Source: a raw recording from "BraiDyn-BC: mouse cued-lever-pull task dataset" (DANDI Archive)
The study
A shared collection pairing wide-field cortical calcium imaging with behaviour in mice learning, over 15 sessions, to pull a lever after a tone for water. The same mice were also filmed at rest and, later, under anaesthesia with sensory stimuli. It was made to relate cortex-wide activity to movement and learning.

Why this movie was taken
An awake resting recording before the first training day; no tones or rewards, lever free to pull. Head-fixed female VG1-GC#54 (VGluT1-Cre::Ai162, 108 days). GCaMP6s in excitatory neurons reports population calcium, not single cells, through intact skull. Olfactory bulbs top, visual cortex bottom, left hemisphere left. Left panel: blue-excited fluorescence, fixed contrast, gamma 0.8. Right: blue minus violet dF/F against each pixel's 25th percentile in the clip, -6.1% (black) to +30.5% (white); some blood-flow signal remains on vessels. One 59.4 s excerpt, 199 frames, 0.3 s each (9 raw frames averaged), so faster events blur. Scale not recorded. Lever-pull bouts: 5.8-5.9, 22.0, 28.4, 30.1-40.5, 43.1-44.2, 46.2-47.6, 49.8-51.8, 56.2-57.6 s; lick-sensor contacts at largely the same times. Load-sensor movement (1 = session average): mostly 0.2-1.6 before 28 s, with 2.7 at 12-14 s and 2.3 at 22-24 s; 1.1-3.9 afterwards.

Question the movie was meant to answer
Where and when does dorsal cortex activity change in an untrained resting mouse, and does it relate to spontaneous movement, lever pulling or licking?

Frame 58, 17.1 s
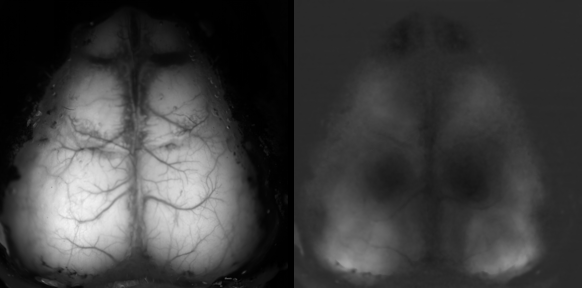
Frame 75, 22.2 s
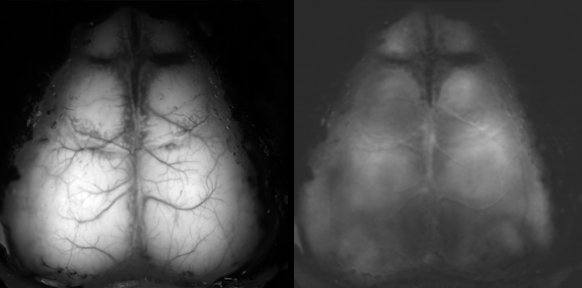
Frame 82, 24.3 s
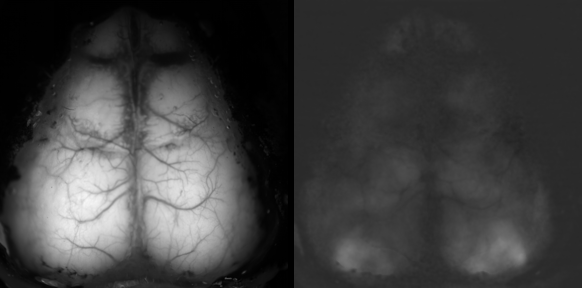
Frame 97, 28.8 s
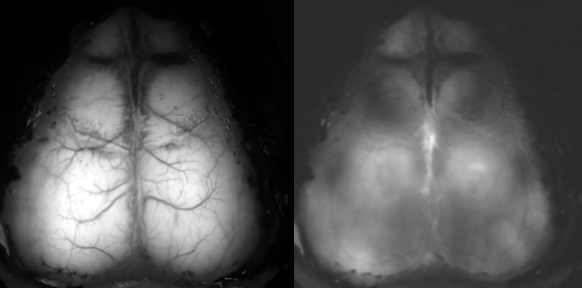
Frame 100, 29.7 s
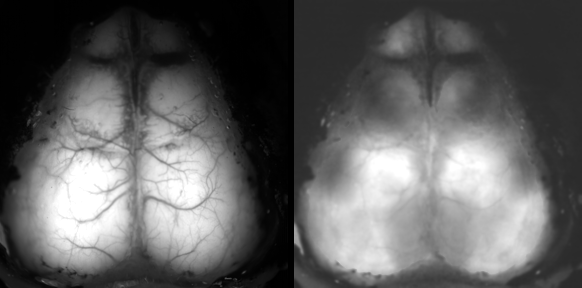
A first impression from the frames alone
Visual cortex tends to fire again about 1-2.5 s after movement or a lever bout stops. Seen: visual activity reappears after many bout ends. It is strong at 15.0-15.9 s (movement interval ended about 14 s). Later examples are 24.3 s (pull at 22.0 s), a right focus at 45.6 s (bout ended 44.2 s), paired foci at 49.2 s (47.6 s), a bilateral burst at 53.7 s (51.8 s) and a rebound at 59.4 s (57.6 s). The last two come at nearly the same delay, while frontal and lateral somatosensory cortex sit slightly below baseline. The notes call visual bursts only loosely tied to movement, but zero-lag correlation would miss an offset response. Inference: release from movement-linked suppression, an arousal rebound or a post-movement eye movement. Against it: visual bursts also occur without a preceding bout (1.8, 10.5 s), and others start near pull onset (43.2, 49.5 s), so chance alignment is possible.

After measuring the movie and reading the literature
Visual cortex shows no reliable rebound after movement
Bursts of activity in a mouse's visual cortex sometimes follow the end of a lever pull, but across 31 pull endings in three recordings from two mice they were no stronger than at random moments.

The proposal was that visual cortex in this resting mouse fires again 1-2.5 s after movement or a lever bout ends. Eye, pupil and full-rate movement records were not available, so causes are untested. I measured posterior visual and trunk/limb somatosensory cortex in every frame against the recorded events.

The activity is real: raw blue and corrected signals agree (r=0.98). But 1 of 6 named examples is an isolated burst after an ending, at 53.7 s. The 15 s event began rising at 13.5 s, within the movement bin. The 45.6 s focus is the tail of a falling signal. The 49.2 s foci are the foot of a rise peaking with the next pull. The 24.3 and 59.4 s changes are 3-5%. Two omitted endings, 5.9 and 40.5 s, show no rebound of their own.

Over all bout endings, visual activity at 1-2.5 s was 6.98% in this movie, against 5.93% at shifted times (n=7, p=0.27). In two task recordings, one from the same mouse, it was below chance. All 31 endings gave 3.08 against 4.18% (p=0.95), and 10 of 31 exceeded their movie's mean. Fitting pull onset and offset together leaves no positive offset term in any of the three movies. The pooled test finds an added 6% bump every time, but this clip alone finds it in 37% of simulations. This movie does lean positive in several windows, and its large bursts follow 3 of 7 endings against about 27% expected. A small effect confined to rest is therefore not excluded.

The same methods see pull onset: visual activity rose at 7 of 8 onsets here and 9 of 11 in rec_16130945, but at only 9 of 14 in rec_16130968, where the joint fit finds nothing. So the onset link holds in two of three movies. Several bouts here start within 2.6 s of the last ending, so the window catches the next onset; frequent spontaneous visual bursts, also seen in a mouse that hardly pulls, can supply the rest. That onset activity reflects arousal or facial movement is inference; the source paper says visual activity in its onset-aligned example matches pupil dilation.

Frame averaging cannot make such a delay. Display clipping limits sizes, not timing, while the 59 s excerpt and 2 s movement bins make chance alignments easy. The nearest paper I opened, PMC10120783, reports frontal rather than visual activation after spontaneous walking stops; PMC10089924 reports low-frequency resynchronisation. Nothing new is established. The idea should be dropped as a tendency; a rebound after large body movements rests on two events and is worth only a check with full-rate load and eye data.

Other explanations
1) Release from movement-linked suppression or arousal rebound: about 5%. For: 53.7 s; main load-bin ends at 14 and 52 s give 15.3 vs 5.7% (nominal p<0.001, but n=2 and mostly the 15 s event; other four movies p=0.33-0.87); visual signal is low just after many task endings. Against: 10 of 31 endings above the movie mean; visual cortex is raised, not suppressed, during most main bouts; no offset term beyond onset in any of 3 movies.
2) Visual activity outlasting body movement in large arousal events: about 10%. For: 13.5-16.8 s plateau while somatosensory falls; visual lag of +0.3 s in main. Against: lag 0, 0, -0.6 s and undefined (peak r 0.12) elsewhere.
3) Post-movement saccade or eye opening as the cause of single bursts such as 53.7 s: about 5% as an explanation of a tendency; untested, although right-eye video exists in the database.
4) Blood-flow, motion or display artefact: under 3% for the bursts. Corrected and raw blue signals agree (r=0.98), and raw blue gives the same null offset result. Display floor clips up to 96% of left-ROI pixels in 12 quiet frames before 12.3 s, and white clips up to 29% at 14.7-16.5 s, so trough and plateau sizes are bounds; timing is unaffected. Slight lateral negatives may be haemodynamic undershoot. Averaging 9 raw frames (0.3 s) cannot create a 1-2.5 s delay, but the 2 s load means make movement ends uncertain by up to 2 s, and a 59 s excerpt makes chance alignment more likely.

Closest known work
Nearest: PMC10120783 (opened, passages): wide-field calcium in mice with a 3 s post-stop window; after spontaneous locomotion stops the unique increase is in anterior M2, no visual rebound in the passages read; locomotion, not lever pulls. 
PMC12307678 (opened, passages): same dataset, onset-aligned visual activity matches pupil. 
PMC10089924 (opened, passages): low-frequency LFP synchrony in mouse visual cortex aligned to movement offset, dependent on astrocyte Adra1a; LFP/astrocyte measures, not a population-calcium burst at 1-2.5 s. 
PMC9671502 (opened, passages): wide-field, self-initiated lever pulls; visual cortex least informative before pulls; offset not seen in the passages. 
PMC10506534 (opened, passages): saccade-responsive visual neurons, for the eye-movement rival. 
PMC11281783, PMC5030095 (abstracts only): locomotion-state signals in visual cortex. 
Left as new: nothing established; only a negative result in three short clips.

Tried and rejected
Offset windows 0.5-2, 1-2.5, 1.5-3 s; gap merging 0.6 and 1.5 s; step test (main -0.36, p=0.58); peak-hit test at prominence 3-10; left, right, lateral, wide ROIs; slope (pool +0.80, p=0.11); clean endings; load-bin ends; leave-one-out; adding the reader's 14 s end (7.7 vs 6.0, p=0.15); joint onset/offset regression; raw blue trace. None gives a repeatable offset response; the one nominal hit (main load ends, n=2) did not replicate, and main leans positive without reaching significance. Positive controls: somatosensory onset responses in all three pulling movies and injected bumps. Limits: 8-bit display pictures with some clipping, 2 s load means, no eye or pupil trace, one rest clip with many pulls, two mice in the pull tests.

